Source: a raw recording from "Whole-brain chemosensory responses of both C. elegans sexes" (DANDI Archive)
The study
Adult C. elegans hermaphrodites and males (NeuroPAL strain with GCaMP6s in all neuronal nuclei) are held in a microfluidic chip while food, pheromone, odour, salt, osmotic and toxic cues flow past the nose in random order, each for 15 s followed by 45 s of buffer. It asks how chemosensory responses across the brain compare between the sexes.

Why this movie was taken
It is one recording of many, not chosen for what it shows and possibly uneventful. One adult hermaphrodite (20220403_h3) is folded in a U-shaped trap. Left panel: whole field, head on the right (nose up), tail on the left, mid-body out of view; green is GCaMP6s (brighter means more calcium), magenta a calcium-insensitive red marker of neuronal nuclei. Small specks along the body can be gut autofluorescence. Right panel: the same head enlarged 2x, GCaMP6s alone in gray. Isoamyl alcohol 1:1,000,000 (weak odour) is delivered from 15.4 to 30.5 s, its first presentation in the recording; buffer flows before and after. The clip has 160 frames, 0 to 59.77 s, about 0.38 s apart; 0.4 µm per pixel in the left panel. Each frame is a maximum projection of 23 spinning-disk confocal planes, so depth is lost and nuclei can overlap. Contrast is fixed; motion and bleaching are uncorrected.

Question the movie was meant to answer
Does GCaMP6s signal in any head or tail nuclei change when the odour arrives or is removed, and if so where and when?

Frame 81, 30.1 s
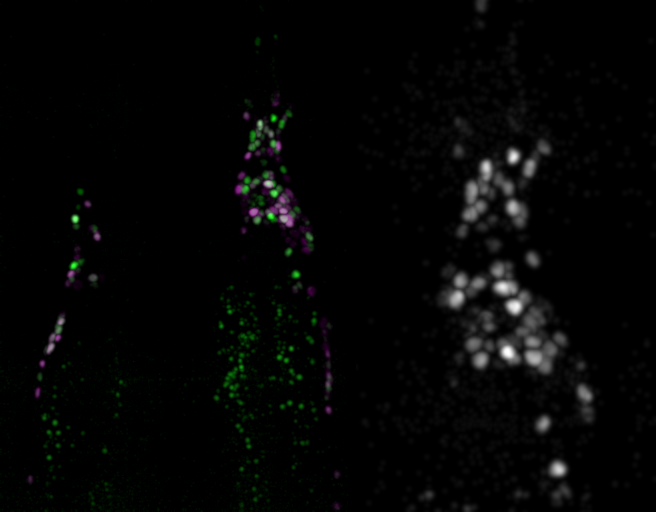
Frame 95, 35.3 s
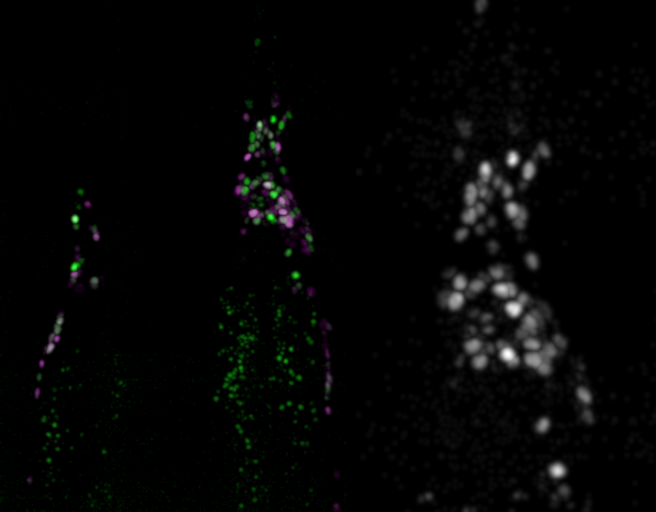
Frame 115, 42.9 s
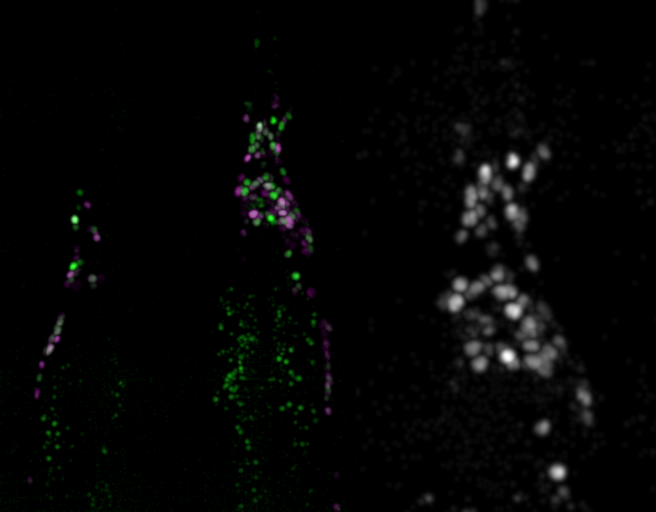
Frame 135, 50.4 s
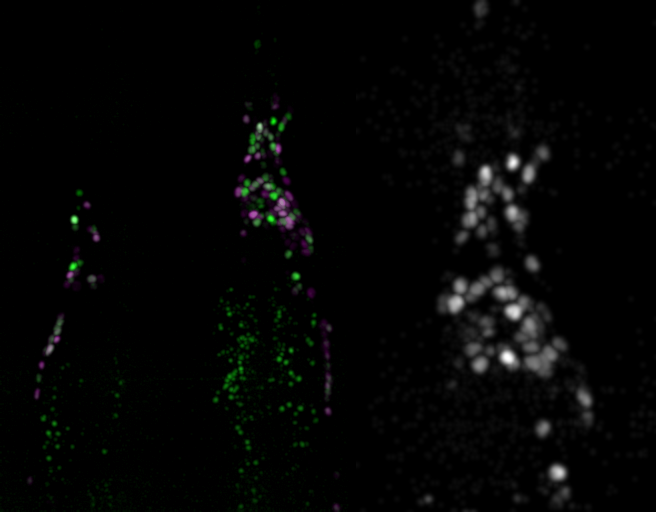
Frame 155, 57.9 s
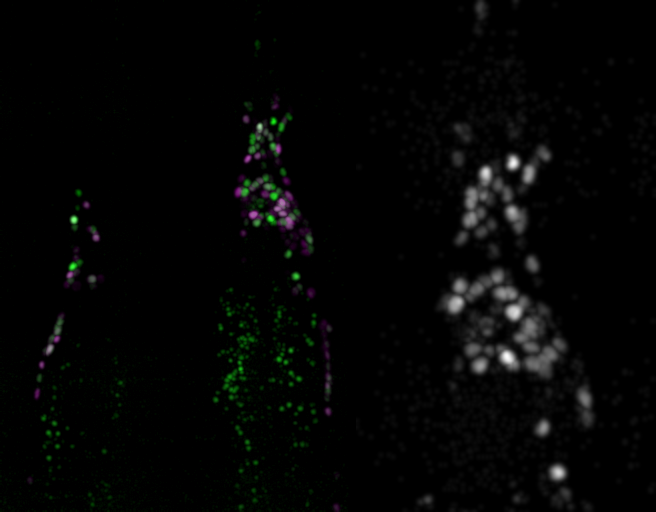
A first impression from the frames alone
The nuclei that switch on in mid-odour stay on, so the network ends in a different state from its start. A nucleus at the rear edge of the anterior group is not discernible at 0 to 22 s, appears by about 25.6 to 27 s, and is still clear at 59.8 s. A rear nucleus beside the long-bright cell is faint at 0 s, distinct after the switch, and still distinct at the end despite a partial decline. This qualifies the notes' reading that the network returns near its starting pattern: the first risers do, but part of the second set holds for over 30 s. A long-lasting alternative command state, or an odour-triggered state that outlasts the odour, are both inferences.

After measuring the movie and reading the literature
Neurons brightening mid-odour stay about half lit
In one worm, 12 nerve cells that had been dimming since the film began brightened around the end of a weak odour pulse, and 8 of them kept at least half of that rise to the film's end; this is probably one step of the brain's own slow activity cycle, though an effect of the odour on its timing was not ruled out.

What could not be tested comes first: this is one trial in one worm, with no stimulus-free clip and nothing after 59.8 s, so whether the odour caused the change is open.

Twelve of 34 active nuclei form a late-rising set. Eight of the 12 kept at least half of their green rise to the last seven seconds; four did not. The nucleus at the rear edge of the anterior group went from 0.09 to 2.20 and ended at 1.94, keeping 0.67. The two named rear and flank nuclei kept 0.49 each. The rise began near 25 s in these three, 9 s into the odour, but others reached half height only after the odour left.

"Switch on" is too strong. All 12 were falling in the second channel before they rose, and 11 of 12 in green. Nine of 34 active nuclei had risen and nine had fallen before the odour arrived. The clip thus starts in mid-change. Its end is unlike its start (pattern correlation -0.03), and 10 of 12 late nuclei end above their starting green level.

Could processing have made this? Depth projection hides overlap; the anterior nucleus keeps its shape and place while brightening, but single crowded rear nuclei are less secure. Registration removes 2.4 px of drift, and fading runs the opposite way. The one-minute excerpt does matter: it makes a returning state look like a new one, and cuts off its end. A further caution is that magenta, described as calcium-insensitive, follows green in six of six movies. Exchanged labels or optical leakage would explain it; which is unknown.

The best explanation, about 70%, is the self-generated command cycle of a restrained worm. Slow antiphase switching is visible in the maps of all five other movies. Moderate switches ignore the stimulus: 5 of 18 fall inside it, near the expected quarter. Against this, the strongest switches lean to it, 4 of 7, which is weak evidence that cues bias timing. A lasting odour state is not supported: no green nucleus in the two other isoamyl alcohol worms met the holding rule, against 7 of 34 here.

The nearest paper I opened, PMC13661047, reports anticorrelated, prolonged AVA and RME activity weakly tied to stimulus onset and open to sensory bias. PMC8570696 describes stable, mutually exclusive motor states. What is left as new is one instance with this odour. Cell identities are inferred. The source paper was not found.

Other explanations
1. Odour biases when an internal switch happens, without storing it, about 14%. For: 4 of 7 strongest switches fall within the stimulus; isoamyl alcohol worms switch at 26.7, 25.6 and 32.7 s; sensory input is reported to bias AVA/RME. Against: 5 of 18 moderate switches, as expected by chance; the third isoamyl alcohol switch comes after odour removal.
2. Odour-triggered state that itself outlasts the odour, about 10%. For: 8 of 12 nuclei hold. Against: held set in 0 of 2 other isoamyl alcohol worms, whose new states reversed by about 50 s.
3. Motion, focus or uncovering: under 2% for A; not excluded for single crowded nuclei B-D.
4. Channel label exchange or leakage does not create the event, but green may be a weak copy of magenta (slopes 0.095-0.122 in my units, 6 of 6 movies). Raw metadata would decide. The grey panel repeats green (r 0.997 for A), so it is no independent check.

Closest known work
Nearest opened: PMC13661047 (passages). Same: restrained NeuroPAL-GCaMP6s worms in a microfluidic chip; anticorrelated AVA and RME clusters, prolonged and weakly correlated with stimulus onset; its caption lists AVA/RME-type traces under buffer alone (figure not seen). It credits Kato et al. 2015. Differs: bacterial cues, named cells. Left as new: only this instance with isoamyl alcohol.
PMC8570696 (passages): reversal and forward states are mutually exclusive and stabilised; sustained AVA epochs in immobilised worms. Differs: RIM manipulation.
Abstracts only: PMC8139836, PMC8660023, PMC13277833, states outlasting stimuli in other assays; PMC8600271, isoamyl alcohol responses in AWC and AWB.

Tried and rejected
- Motion or uncovering as cause for nucleus A: rejected.
- Bleaching: wrong direction.
- Magenta as a calcium-free control: rejected, it follows activity in 6 of 6 movies. Used as a second readout for timing; holding was counted in green because three nuclei clip in magenta.
- My first statement that half to three quarters was held: narrowed to 8 of 12 nuclei keeping at least half.
- Independence of all switches from the stimulus: not claimed; the strongest ones lean to it.
- Cell identification: not possible from this projection.

